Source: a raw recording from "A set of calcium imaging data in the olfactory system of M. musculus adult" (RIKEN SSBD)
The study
In vivo two-photon GCaMP imaging of adult mouse olfactory sensory neurons, their axon terminals in bulb glomeruli, and mitral/tufted cells, comparing activity during nasal airflow and during odors at several dilutions.

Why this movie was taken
It is one trial of a concentration series (amyl acetate and ethyl hexanoate at different dilutions, plus no-odor blanks), made to compare responses across odors and dilutions. A tracheotomized mouse receives artificial sniffing, one cycle per 0.6 s (inferred). The odor, amyl acetate 1:900, is inferred from the file label. GCaMP3 reports calcium in mitral/tufted cells, inferred to be dendrites in glomeruli. Both panels show the same 509 x 24 µm strip, 0.66 µm per pixel, enlarged 3x. Top: fluorescence in gray, lightly smoothed. Bottom: dF/F against the 48-53 s mean, blurred 4 µm: black no change, red +30%, yellow +80%, white +150% or more, blue -25%, cyan -50%. There are 207 frames, 0.106 s apart, each the mean of 3 scans, from 48.0 to 69.8 s of a 73 s recording. Stimulus times are not recorded; onset near 55 s is inferred from other trials in the series, and offset is unknown. Motion, bleaching and detector offset are not corrected, so tissue shifts can mimic dF/F changes.

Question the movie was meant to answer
Does mitral/tufted calcium signal change along the strip around the inferred odor time, and if so where, in which direction, when and for how long?

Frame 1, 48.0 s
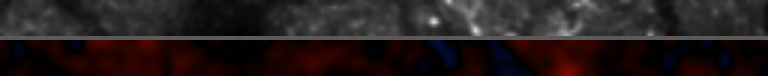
Mitral and tufted cells are the output neurons of the olfactory bulb. Each typically sends one apical dendrite into a single glomerulus, where it branches into a tuft and receives glutamate from the axons of sensory neurons that express the same odorant receptor. Periglomerular and short-axon cells shape that input, often by inhibition, so an odor can raise a tuft's calcium in one glomerulus and lower it in a neighbour. Here the GCaMP3 signal shows mottled neuropil in several patches, probably the dendritic tufts of different glomeruli. A wide dim gap and narrower ones separate them, perhaps space between glomeruli or blood vessels. The brightest spots and strands probably are thicker dendrites or strongly expressing processes, since resting brightness reflects expression as well as calcium.

Artificial sniffing already drives air through the nose, and airflow alone can excite some sensory neurons mechanically, so this is a ventilated baseline rather than silence. Amyl acetate will test which glomeruli respond beyond it. For now the tufts sit close to baseline: calcium is slightly above the reference mean over much of the strip, with no patch strongly active. Small dips flank the bright strands, where slight tissue movement could produce them, so I would not call them inhibition.

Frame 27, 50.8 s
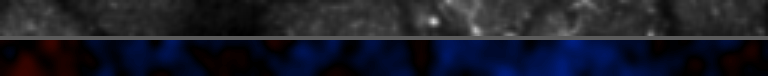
The output neurons are still in their ventilated baseline, and most tufts rise and fall once per 0.6 s sniff. The rhythm is strongest in the tufts between the bright dendrites and the far end, which peak near 48.6, 49.3, 49.8 and 50.4 s at about 5-12% above the reference mean and sink about as far below between. They are in a trough now, so the slight elevation at the start was one phase of this cycle rather than a raised resting level. The patch at the opposite end of the strip runs in antiphase.

Known airflow-coupled input could produce this: even without odor, nasal airflow excites sensory axons, partly through mechanosensation, and output neurons differ in their preferred sniff phase (PMC7378796). Tissue moving through the focal plane is the alternative. The brightest dendritic spot hardly moves sideways with the sniff, but that does not exclude a shift in depth. A trough like the present one is not inhibition; an odor response must outlast or exceed these swings.

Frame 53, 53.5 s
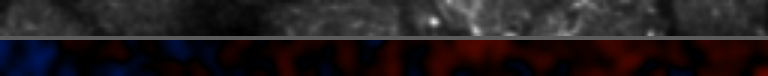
The output neurons keep their airflow rhythm, and no glomerulus has broken away from it. The tufts between the bright dendrites and the far end peak near 51.1, 51.6, 52.2, 52.9 and 53.4 s, one sniff apart, while the patch at the opposite end again runs in antiphase.

The rhythm follows the tissue's units: it is large in one patch, weak in others, and reverses sign across the dim gap between the end patch and its neighbour. In the no-odor trial the same patches swing with the same relative phases. That map fits glomeruli receiving airflow-driven sensory input of different strength and phase, a pattern known from mechanosensory input elsewhere. A rigid tilt of the tissue would more likely grade smoothly along the strip, although a small depth movement could still contribute.

The present rise precedes the inferred odor time and matches earlier swings, so I would not call it an odor response.

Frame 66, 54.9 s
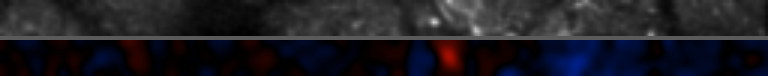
The output neurons still show no glomerulus-wide odor response, only their airflow rhythm. Signal in the bright-dendrite glomerulus and the neighbouring tufts is above the reference mean near 53.5, 54.1 and 54.7 s, one 0.6 s cycle apart, and lower between these peaks.

Each fall takes 0.2-0.3 s and amounts to only about 10-15% of resting signal. GCaMP3 can follow that: in beating heart cells its fluorescence decays in about 0.2 s (PMC4630588). The speed therefore does not require tissue motion, and airflow-driven calcium remains a good explanation.

The strongest spot, at 54.8-54.9 s, lies along a dendritic strand beside a dip, and the bright dendritic spot next to it now sits about 0.5 µm from its place at 48-53 s. A small tissue shift therefore probably produced that pair. The tufts beyond are below the mean at their usual sniff trough, as at 53.7 and 54.4 s, so this is not inhibition. If odor is arriving near 55 s, it has not yet visibly changed the tufts.

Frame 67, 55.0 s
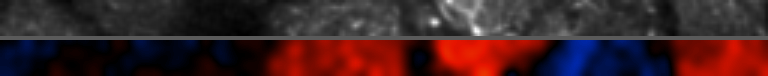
The output neurons have probably begun their odor response: within 0.1 s, calcium jumps by roughly 20-30% in three separate patches of tuft. These are the patch beside the wide dim gap, the one holding the bright dendrites, and the one at the far end. Each rise fills its patch and largely stops at the narrow gaps, as expected if each is a glomerulus whose mitral and tufted dendrites are excited together by sensory axons.

Tissue motion explains this poorly. The dendrites brighten in place, the rise exceeds the earlier swings, and it comes about half a sniff cycle after the last peak, when signal previously fell. The spot at 54.8-54.9 s still looks like a small shift of the strand, because the other two patches were at baseline then.

Tufts beyond the wide gap stay near baseline, so the response is selective. The patch between two active ones is about 8% below the mean, its usual sniff-trough level, so inhibition remains unproven.

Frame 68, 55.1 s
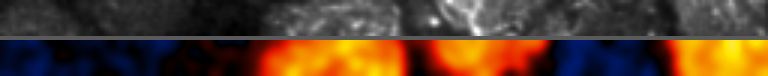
The odor response is now clear: within another 0.1 s the rise roughly triples in the two larger glomeruli, to about 60-70% above the reference mean, and doubles to about 55% around the bright dendrites, where it is strongest on one side. This is well beyond any airflow swing, and the fine dendrites brighten in place, so tissue motion cannot be the main cause.

Sensory axons are probably still releasing glutamate within one sniff. In other bulb recordings, external tufted cells and glutamate spillover between sister dendrites amplify such input, and spikes travelling into the tuft open calcium channels; any of these could be at work. GCaMP3 also lags calcium, so part of the climb may be the sensor catching up.

The rise still ends sharply at the gaps. The patch between active glomeruli stays slightly below its mean without deepening, and the tufts beyond the wide gap dip only weakly, so lateral inhibition is still not shown.

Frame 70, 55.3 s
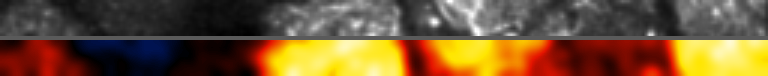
The three active glomeruli are nearing the crest of their first sniff response. The far-end tufts reach about 100% above the reference mean by 55.2 s and barely rise after that; those beside the wide gap pass 80% and are still climbing, near 100%, at 55.3 s; the bright-dendrite tufts level off at about 75% on their stronger side. Calcium entry probably slows as the sniff's glutamate pulse wanes or local inhibition catches up; GCaMP3's own lag also shapes this curve.

Weaker signals now appear elsewhere. The tufts between two active glomeruli go from below the mean to about 13% above it. This falls on their expected 0.6 s airflow peak and barely exceeds earlier ones, so it need not be odor.

At the far end beyond the wide gap, one patch jumps from its mean to roughly 15-25% within 0.1 s, about 0.3 s after the first three began and off its own airflow peak. That glomerulus may be recruited later, through weaker sensory input. Its neighbour stays slightly low when its airflow peak is due, but one missed peak proves little.

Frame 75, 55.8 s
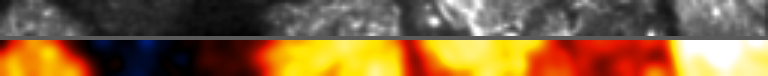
Sniff-paced drive now looks glomerulus-specific. In the far-end glomerulus, tufts dip to about 90% at 55.4 s, then climb to about 140% by 55.7 s and past 150% at the core. This second rise comes one 0.6 s cycle after the first, as expected if a fresh sniff releases glutamate before GCaMP3 calcium has decayed. The bright-dendrite glomerulus does the same, dipping to about 65% and climbing to about 95%, above its first crest. The one beside the wide gap instead peaks near 55.5 s at about 110% and falls to 85% by now, with no second rise: its next sniff adds little or nothing. Receptor adaptation, presynaptic inhibition or local inhibition could do this.

The late patch beyond the wide gap is probably a real recruit: it partly falls back, then reaches roughly 60%, far beyond airflow swings. Its rises trail the main ones by 0.2-0.3 s, consistent with weaker input. Its neighbour has now missed two airflow peaks, staying a few percent low, an early hint that its input is suppressed.

The tufts between active glomeruli return near baseline, then reach 25-30%, twice their usual airflow peak, so weak excitation is likely.

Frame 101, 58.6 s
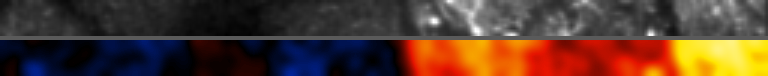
The glomeruli now separate into transient and sustained responders. In the one beside the wide gap, tuft calcium halves by 56.3 s, is almost at baseline by 56.8 s and then stays about 5% below it. It falls straight through the following sniffs, so its drive probably collapsed near 55.5-55.8 s. Receptor adaptation, presynaptic inhibition of sensory axons or local inhibition of the tufts could do this. Its small airflow swing also disappears, and the no-odor trial shows no such undershoot, so lingering suppression fits better than bleaching.

The late recruit fades sniff by sniff, with peaks of about 65, 50, 30 and 20%, reaching baseline near 58.2 s. Its neighbour, never excited, stays about 4% low and loses most of its airflow swing while other patches cycle strongly, so the odor probably suppresses its airflow-driven input. The far-end glomerulus eases from about 140% to 95% at its peaks, and the bright-dendrite one from about 95% to 55%, still cycling with each sniff; odor is probably still present.

The tufts between those two hold 25-45%. In the ethyl hexanoate trials they stay near baseline beside an equally active bright-dendrite glomerulus, so stray light is not their main signal: they are probably weakly excited.

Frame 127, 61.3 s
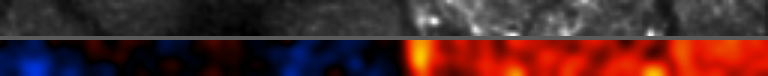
The sustained responders still receive a pulse of drive each sniff while their calcium slowly declines. Far-end tufts peak once per 0.6 s at about 95, 80, 75, 70 and 55% from 58.7 to 61.0 s, and are near 40% now on the way down; the bright-dendrite glomerulus follows in step, from peaks of about 55% to 40%. Each sniff probably adds less calcium than the last, through receptor adaptation, growing inhibition or falling odor. No abrupt collapse marks an offset.

The tufts between them mostly keep 20-30%, supporting weak excitation, but their airflow swing shrinks. Beyond the wide gap, the late recruit's neighbour stays a few percent low with its airflow rhythm still muted, so its suppression outlasts ten sniffs. The late recruit itself slips below its mean at the end. The transient glomerulus remains slightly low.

A separate process at the edge beside the dark gap slowly brightens in place, from about 40% to 60%. It scarcely follows the sniff and its outline does not shift, and the same process brightens in the other odor trials but not without odor. It is therefore probably a slowly activated dendrite or cell rather than drift.

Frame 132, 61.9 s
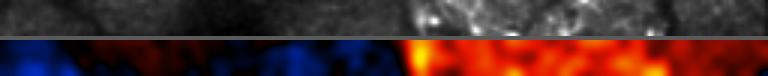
Several glomeruli change together, as if odor delivery has just ended. The far-end tufts, near 43% at 61.2 s, fall to 26% by 61.5 s, make no new peak with the next sniff and are near 15% now: that sniff probably delivered too little glutamate to replace the calcium being cleared. The late recruit's neighbour, muted since the odor began, regains its airflow peaks from 61.2 s. The late recruit itself sinks to about -10% and stops swinging, which looks like after-suppression. In the companion odor trials, active glomeruli also lose their drive within about a second of 61 s, so an offset near 61 s is likely, although it was not recorded.

The bright-dendrite glomerulus dips to about 20% at 61.5 s, then climbs to about 40-50% at 61.7 s, so airflow or lingering odor still drives it. The tufts between rise from about 20% to 30-35%, as if freed from inhibition or given extra input. Such opposite changes mean the circuit, not fading odor alone, sets what follows. The transient glomerulus stays slightly low.

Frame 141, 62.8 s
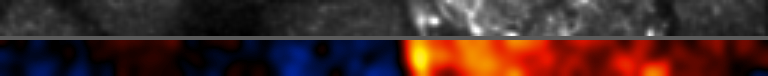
The glomerulus with the bright dendrites is still being driven sniff by sniff, while the far-end one has lost nearly all its excitation. In the first, tuft calcium drops to about 20-25% at 62.0 s, climbs to 50-55% by 62.4 s, dips to about 30% at 62.6 s and rises again to about 50%. These troughs keep the 0.6 s spacing, and the peaks are growing slightly although odor has probably ended, so each airflow pulse, or odor left in the nose, still excites this glomerulus. In the ethyl hexanoate trials the same dendrites lose their drive soon after 61 s, so this after-response is specific to the odor rather than a movement of the tissue.

The far-end tufts fall to about 8-10%, with only a slight upturn at 62.3 s. The tufts between crest at 35-40% at 62.1 s and ease to about 20%.

The late recruit is not re-excited: it stays 3-9% below its mean, with a weak rhythm. The 62.4 s rise beyond the wide gap belongs to its neighbour, whose airflow swing is fully back. The transient glomerulus stays slightly low.

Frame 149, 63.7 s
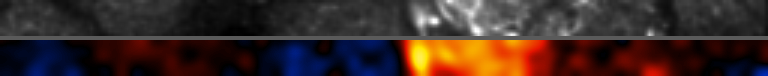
The drive has narrowed to the glomerulus with the bright dendrites, while the tufts between it and the far-end glomerulus lose most of their weak excitation. In the first, tuft calcium peaks near 60% at 62.9 s, falls to about 35% by 63.3 s and climbs to about 65% by 63.6 s. Its peaks have grown over the last three sniffs, even though odor has probably ended. Release from inhibition, or sensory axons left more responsive to airflow or residual odor, could strengthen each pulse.

The tufts between keep roughly 20% through 63.3 s, then drop to about 10% by 63.6 s and nearer baseline in places, just as their neighbour rises. Their own airflow swing is now much weaker than before odor. The opposite changes rule out stray light as their main signal. Local adaptation, lateral inhibition or loss of sensory drive fits.

Far-end tufts approach baseline and the transient glomerulus stays slightly low, without its airflow swing. Beyond the wide gap, the late recruit and its neighbour are back to their antiphase airflow rhythm, with the recruit still slightly low.

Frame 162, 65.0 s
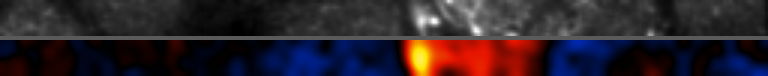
The glomerulus with the bright dendrites is still the only large responder, and its drive is starting to wane. Its tufts cycle with each sniff from about 35% at 63.9 s to 62% at 64.1 s, 33% at 64.5 s, 57% at 64.7 s and about 30% now. Successive peaks and troughs are both lower, so each airflow pulse probably brings back less calcium. Its peaks exceed its pre-odor airflow swing several-fold, so the after-response persists.

The slow process at the edge beside the dark gap stays near 100% at its core, barely touched by these swings. It keeps its place and outline and has risen since early in the odor, so it probably is a dendrite or cell holding calcium rather than tissue drifting in.

The tufts between have lost their excitation: those nearest the bright dendrites slip below the mean by 64.6 s and to about -10% by 65.0 s, with almost no airflow swing left. Patches beyond the wide gap swing normally, so a general loss of airflow is excluded and local suppression or lost sensory input is likelier. The transient glomerulus remains slightly low.

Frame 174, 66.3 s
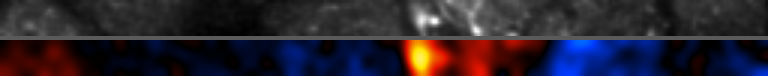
The last strongly driven glomerulus, the one with the bright dendrites, keeps losing its excitation. Its tufts still cycle with the sniff, but successive troughs deepen, from about 30% at 65.1 s to 23% at 65.7 s and 20% at 66.3 s, and the peaks slip from about 55% to 50%. The side facing the tufts between weakens most. Each sniff probably replaces less calcium as the after-response decays. The late recruit beyond the wide gap rises weakly at these troughs because its airflow rhythm runs in antiphase, as before odor.

The tufts between sink further, to about -20% nearest the bright dendrites, and the low signal spreads across most of their patch. Their airflow rhythm, the strongest on the strip before odor, is now almost absent, and patches on either side keep theirs. Neither bleaching nor a slow focus shift should erase a rhythm in one patch alone, so airflow-driven activity there is probably suppressed. In other mice, suppression of mitral and tufted calcium usually came with reduced glutamate input rather than direct lateral inhibition (PMC8059884). The edge process holds near 100%.

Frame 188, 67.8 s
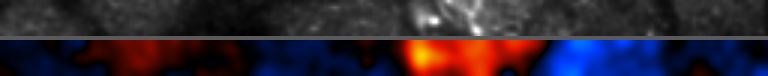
The bright-dendrite glomerulus is still paced by the sniff, and its excitation keeps waning. At the main strand its tufts peak at about 43% at 66.5 s, 36% at 67.2 s and 37% at 67.8 s, and sink to about 15% at 66.9 s and 10% at 67.5 s between. Each airflow pulse probably still brings some glutamate, but less than before. At the far side of the wide gap, the late recruit and its neighbour alternate weakly around baseline, their usual antiphase airflow rhythm.

The tufts between deepen to about -25% on the side nearest the bright dendrites and stay low through every sniff phase, with their own rhythm nearly gone. The low signal stops at the narrow gap, and the far-end tufts beyond it are only slightly low. That patch specificity and the lost rhythm fit suppression of airflow-driven activity better than focus drift.

The process at the edge beside the dark gap begins to fade, from about 100% to 70% at its core without cycling, as a slow loss of calcium in a dendrite or cell would look.

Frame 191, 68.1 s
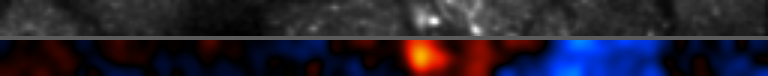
The bright-dendrite glomerulus is between sniff pulses, and calcium in its tufts falls from about 35% to 15% in 0.3 s, with some tuft beside the main strand near baseline. The fall slows over the last step, roughly 0.6 s after the last trough, so it looks like one more turn of the cycle. A fall this quick does not need tissue motion: GCaMP3 in the transient glomerulus halved in about 0.2 s late in its collapse. Beyond the wide gap, the late recruit rises slightly as its neighbour fades, which is their usual antiphase airflow rhythm.

The tufts between hold at about -25% nearest the bright dendrites throughout. A low signal that has lost its own airflow rhythm while others keep theirs fits steady suppression better than drift. The edge process eases a little further, again largely independent of the sniff. The transient glomerulus is returning to its reference mean after its long undershoot.

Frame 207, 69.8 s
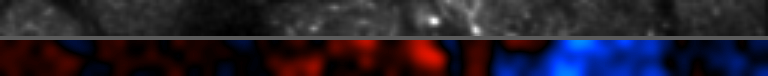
The glomerulus with the bright dendrites still follows the sniff, but its excitation is nearly spent. Its tufts peak at about 30% at 68.4 and 69.0 s and 23% at 69.5 s, and fall below 10% between. The after-response has probably faded toward the ordinary airflow rhythm. On the far side of the wide gap, tufts alternate in their usual antiphase.

The transient glomerulus, long about 5% low, is back at its mean near 68.2 s and rises from 69.3 s to about 7% across the patch, with spots at 15-20%. A weak airflow swing returns with it. Its suppression has probably lifted, and the rise may be a rebound. The 1:8100 amyl acetate trial supports this: there the same glomerulus undershoots, then rises to about 40% from 64 s, while the no-odor trial shows no comparable change.

The tufts between stay at about -25% nearest the bright dendrites and -15% beyond, still without rhythm, so any release is not general. The edge process falls to about 25-30% at its core, keeping its place, as its slow calcium signal decays.

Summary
Mitral and tufted cells carry odor information out of the bulb. Each typically samples one glomerulus through its dendritic tuft, where sensory axons excite it and local interneurons restrain it. During ventilated baseline (48-54.8 s), calcium swung with the 0.6 s airflow, in opposite phase in different patches, probably mainly airflow-driven input. At 55.0-55.1 s, three glomeruli brightened together. The two larger ones reached about 100% by 55.3 s, and the far-end one about 140% by 55.7 s as the next sniff added calcium. A fourth, beyond the wide gap, joined about 0.3 s later.

The responses then diverged. The glomerulus beside the wide gap stopped responding after one sniff and was almost at baseline by 56.8 s; the late recruit faded by 58.2 s. A neighbouring patch was never excited and lost most of its airflow rhythm from 55 to 61 s. Near 61.2 s several patches changed together: far-end drive collapsed, that rhythm returned and the late recruit dipped. Odor probably ended near 61 s. The bright-dendrite glomerulus kept a strong sniff-paced after-response, waning to peaks near 25% by 69.5 s, while the tufts beside it fell below their mean from 64.6 s.

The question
Yes: signal changes clearly near the inferred odor time. Selective increases begin at 55.0 s in three glomeruli, with a weaker fourth from 55.3 s. They last roughly 1.5-2 s beside the wide gap, 3 s in the late recruit, 8 s at the far end and over 14 s around the bright dendrites; the tufts between are raised weakly, by 20-45%, for about 8 s. Decreases are small but real. The late recruit's neighbour stays about 4% low with a muted rhythm through the odor, the transient glomerulus undershoots by about 5%, and the tufts between reach -15 to -25% with their rhythm almost gone (67-69.8 s). The no-odor trial shows no comparable changes, so drift or bleaching is unlikely to be the main cause. The percentages are probably underestimates because detector offset is included. Onset and offset times are inferred, so latency from odor is unknown. At 1:8100 the three main responses recur, while the late recruit is silent and the tufts between respond less, but single trials cannot establish concentration dependence.

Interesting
1. Glomeruli starting within 0.1 s of each other differ several-fold in duration. The transient one quits after one sniff of amyl acetate yet follows every sniff of ethyl hexanoate until about 61 s, so the difference is not fixed by the tufts or the sensor. Receptor adaptation or inhibition could set it. In other mice, much of this diversity was already present in glutamate input (PMC8059884). Imaging glutamate and calcium together here would locate it.

2. After odor probably ends, the bright-dendrite glomerulus stays sniff-driven for over 8 s in both amyl acetate trials but stops by about 62.5 s after ethyl hexanoate. Residual odor or a lasting gain of airflow input could explain this. Confidence in the odor difference is fairly high. Briefly stopping the airflow after odor would test whether airflow is needed, and clean-air flushing would test residual odor.

3. Some patches lose their airflow rhythm along with calcium: one during odor, another long after. The transient glomerulus regains its rhythm as it rises slightly at 68-69.8 s, and at 1:8100 its late rise is larger and earlier. This could be suppression followed by rebound. Confidence is moderate for suppression, low for its source. Varied odor durations, and silencing short-axon or periglomerular cells, would test it.

4. A process at the edge of the bright-dendrite glomerulus brightens slowly to about 100%, outlasts the odor and then fades, barely following the sniff. It recurs in all four odor trials opened and not without odor, so it is probably a slow cellular response rather than drift. Its identity is unknown; tracing it in depth would help.

